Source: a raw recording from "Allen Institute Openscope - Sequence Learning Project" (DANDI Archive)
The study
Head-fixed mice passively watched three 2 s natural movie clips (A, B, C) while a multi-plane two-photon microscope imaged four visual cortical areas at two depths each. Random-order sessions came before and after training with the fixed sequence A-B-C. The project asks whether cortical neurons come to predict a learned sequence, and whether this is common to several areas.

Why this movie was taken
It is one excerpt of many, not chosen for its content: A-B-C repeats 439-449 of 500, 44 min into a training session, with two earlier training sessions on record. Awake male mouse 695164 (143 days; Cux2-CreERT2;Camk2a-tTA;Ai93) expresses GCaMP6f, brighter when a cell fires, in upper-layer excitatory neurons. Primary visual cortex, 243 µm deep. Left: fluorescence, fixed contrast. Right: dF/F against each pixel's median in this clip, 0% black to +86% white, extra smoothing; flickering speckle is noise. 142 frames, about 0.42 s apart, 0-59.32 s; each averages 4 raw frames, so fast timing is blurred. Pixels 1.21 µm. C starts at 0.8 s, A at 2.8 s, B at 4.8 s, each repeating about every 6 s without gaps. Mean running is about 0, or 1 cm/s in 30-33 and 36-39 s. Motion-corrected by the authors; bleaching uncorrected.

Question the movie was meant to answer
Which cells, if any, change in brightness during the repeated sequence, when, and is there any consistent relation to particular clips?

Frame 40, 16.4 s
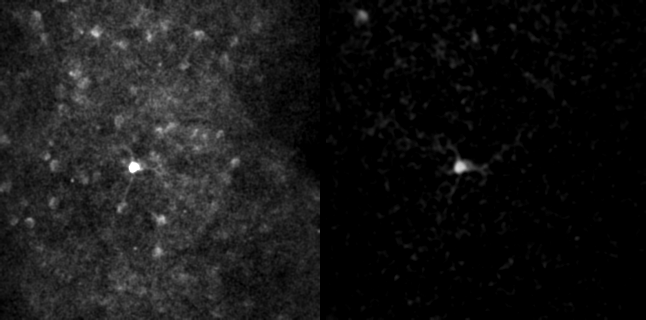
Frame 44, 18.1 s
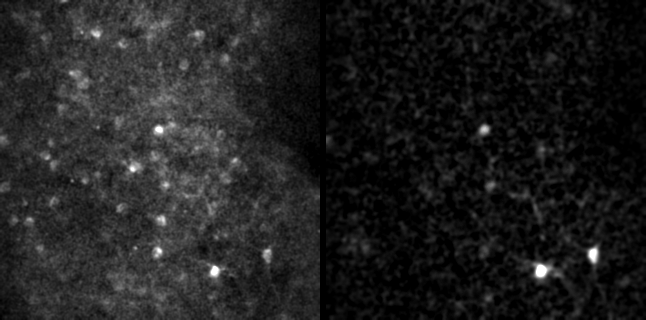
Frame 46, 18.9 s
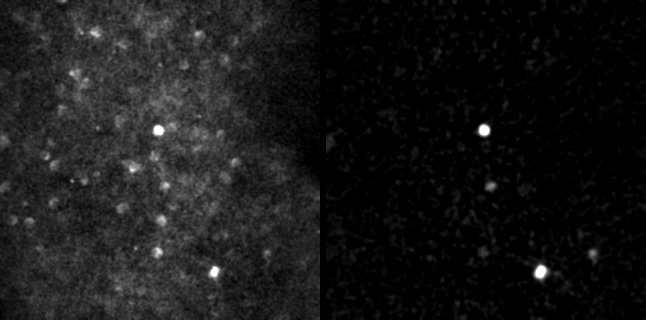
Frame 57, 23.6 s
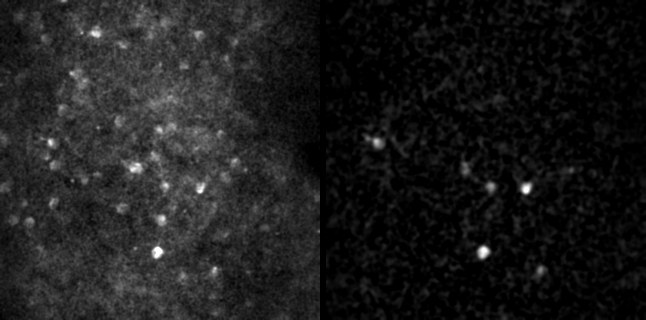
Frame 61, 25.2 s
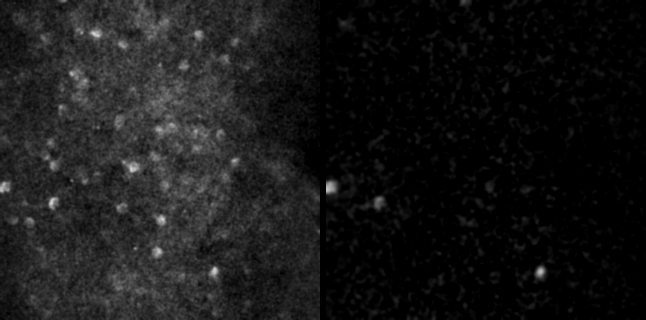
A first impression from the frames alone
A neuron fires 0.3-0.5 s after A onset in six of ten repeats, with a long tail in some repeats. Seen: the soma lights at about 15.1, 27.3, 33.2, 39.1, 51.3 and 57.2 s. Misses are the A presentations starting at 2.8, 8.8, 20.8 and 44.8 s. It also fires off-phase at 29.4 and 55.5 s. The sheets add a weak residual signal at the same soma at 33.7, 34.5 and faintly 35.3 s, and again at 52.2 s, so some repeats may hold an early burst plus later spikes. Known: GCaMP6f normally falls over several hundred milliseconds. Inference: this is the best clip-locked cell. The all-or-none pattern of hits and misses suggests a gating state. Fixed order leaves A drive, effects of C and expectation unresolved.

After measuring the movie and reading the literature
One neuron marks clip A on two days
One cell in a mouse's visual cortex lit up about a third to half a second after the start of the same film clip in 6 of 10 showings, and the cell at the matching place did so in 8 of 10 showings four days earlier, which fits an ordinary but unreliable response to the film, although the same place barely responded in a random-order session before training.

First, what could not be settled. The claim that this cell responds to clip A itself needs A shown out of order, after training, in this mouse; that movie is not here. The nearest test, a random-order minute before training, came out against a fixed A response: at the matched position 1-2 of 10 A showings had a signal, at moments when a neighbouring cell was active.

The observation itself is sound. One soma brightens by 47-82%, 0.33-0.55 s after A begins, in 6 of 10 showings, and is flat in the other four. The surrounding ring hardly changes and the activity is centred on that soma. Of two large off-phase events, the one at 29.4 s is partly the cell above; the one at 55.5 s is its own. In 2 of 6 hits the brightness stays up instead of decaying, on the same soma; later spikes are the likely cause (inferred).

Within this minute the locking is marginal after correction for the cells examined (0.0035 for one of 41). Four days earlier, in the first A-B-C session, the cell at the matching place responds in 8 of 10 A showings and in none of 20 B or C showings. Over both sessions this is 14 of 20 against 0 of 40 in one narrow window. The cell is not alone: 17 of 27 other matched cells keep their profile across these two sessions at r>0.5, while 3 are below 0.2. In another mouse's V1, 12 of 171 detected spots reach half of showings; in an AM movie, 0 of 99.

So the reader's "best clip-locked cell" holds for this excerpt, and so does the warning that A drive, C and expectation are confounded. The gating state does not hold: pre-onset brightness does not differ between hits and misses (p=0.64, only 10 showings), and the earlier session gives graded sizes. Independent trial variability suffices; pupil is unavailable.

The random-order result stays open. The soma is faint there, but the surrounding tissue matches well (0.85 against a mismatched maximum of 0.74), so a missed plane is a weaker excuse than it seems. Field-wide profiles also fail to match training. Learning, order dependence and ordinary drift all predict this.

Averaging four frames blurs latency but cannot produce the phase, and ten of 500 repeats give only a rough rate. The nearest paper opened, PMC8397750, already describes brief, well-timed, stochastic V1 episodes during repeated movies, stable in time over weeks; PMC8397766 describes peaks lost and gained between sessions. What remains is one more example, with a small chance that training or order made it.

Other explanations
1. Chance (under 2%): marginal within this clip after correction, but 8/10 against 0/20 in an independent session (p=8e-6).
2. Neuropil or neighbour (under 3% for the six A hits): small ring change, centroids on the soma, two-cell fit keeps all six; accepted in part for 29.4 s.
3. Sequence-dependent or training-acquired drive, about 15-18%. For: 1-2/10 A responses before training, including four C-to-A transitions, against 14/20 in training; field-wide profiles of random and training sessions do not match (r=-0.01 for 16 pairs, 0.10 for 22); and the tissue patch at the cell matches well in the random movie (0.85; mismatched places median 0.29, maximum 0.74), so missed registration is not an adequate excuse. Against: the soma is faint there (soma/ring 1.13 against 1.34 and 1.80), split-half reliability is low (0.21), and ordinary drift over days would do the same. The response follows A's onset rather than preceding it.
4. All-or-none gating state, under 10% and unsupported: pre-onset field brightness does not differ between 6 hits and 4 misses (p=0.64, a check, low power); running is about 0 at most of both; the earlier session has graded values 0.5, 2.2, 4.1, 5.0, 7.1-9.6. Pupil not available.

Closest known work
PMC8397750 (opened) is nearest: mouse V1 excitatory cells answer repeated natural movies with short (median about 0.6 s), well-timed but stochastic spiking episodes, stable in time and variable in gain over trials and weeks. Its Fig. 1b caption describes one cell's trials over weeks. Differs: 30 s movie, GCaMP6s, no A-B-C training. Left as new: only another example, in a trained fixed order.
PMC8397766 (opened): natural-movie response peaks are gained and lost over weeks, an ordinary reason for absence in the random session. No sequence order.
PMC10849505 (opened): multi-day sequence training in V1 L2/3 changes stimulus-locked and omission responses; 250 ms elements with grey gaps. Bears on rival 3.
PMC10619982 (abstract only): movie-fields in mouse visual areas and hippocampus.

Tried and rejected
Neuropil and neighbour spill for the A hits (rejected; accepted in part for 29.4 s). Chance phase (rejected only through the earlier session). Gating by pre-onset brightness (no difference, low power). Running (1 cm/s only in 30-33 and 36-39 s; most hits at zero). Learning from the random-order comparison (not decidable). Dismissing that comparison as a missed plane (weakened by the patch match of 0.85).
Raw data handling: averaging of 4 frames blurs latency to about 0.4 s and could hide short pre-onset rises, but cannot create a 6-of-10 phase. The 0.42 s sampling is not a divisor trap, since 0/20 B and C showings hit in the same window. dF/F normalisation and display: the fluorescence panel shows the same events. Excerpting 10 of 500 repeats limits the rate estimate (6/10 could easily be 3-9/10).
The clip-bin scan of the random movies is unreliable because few showings inflate the shuffle rate.

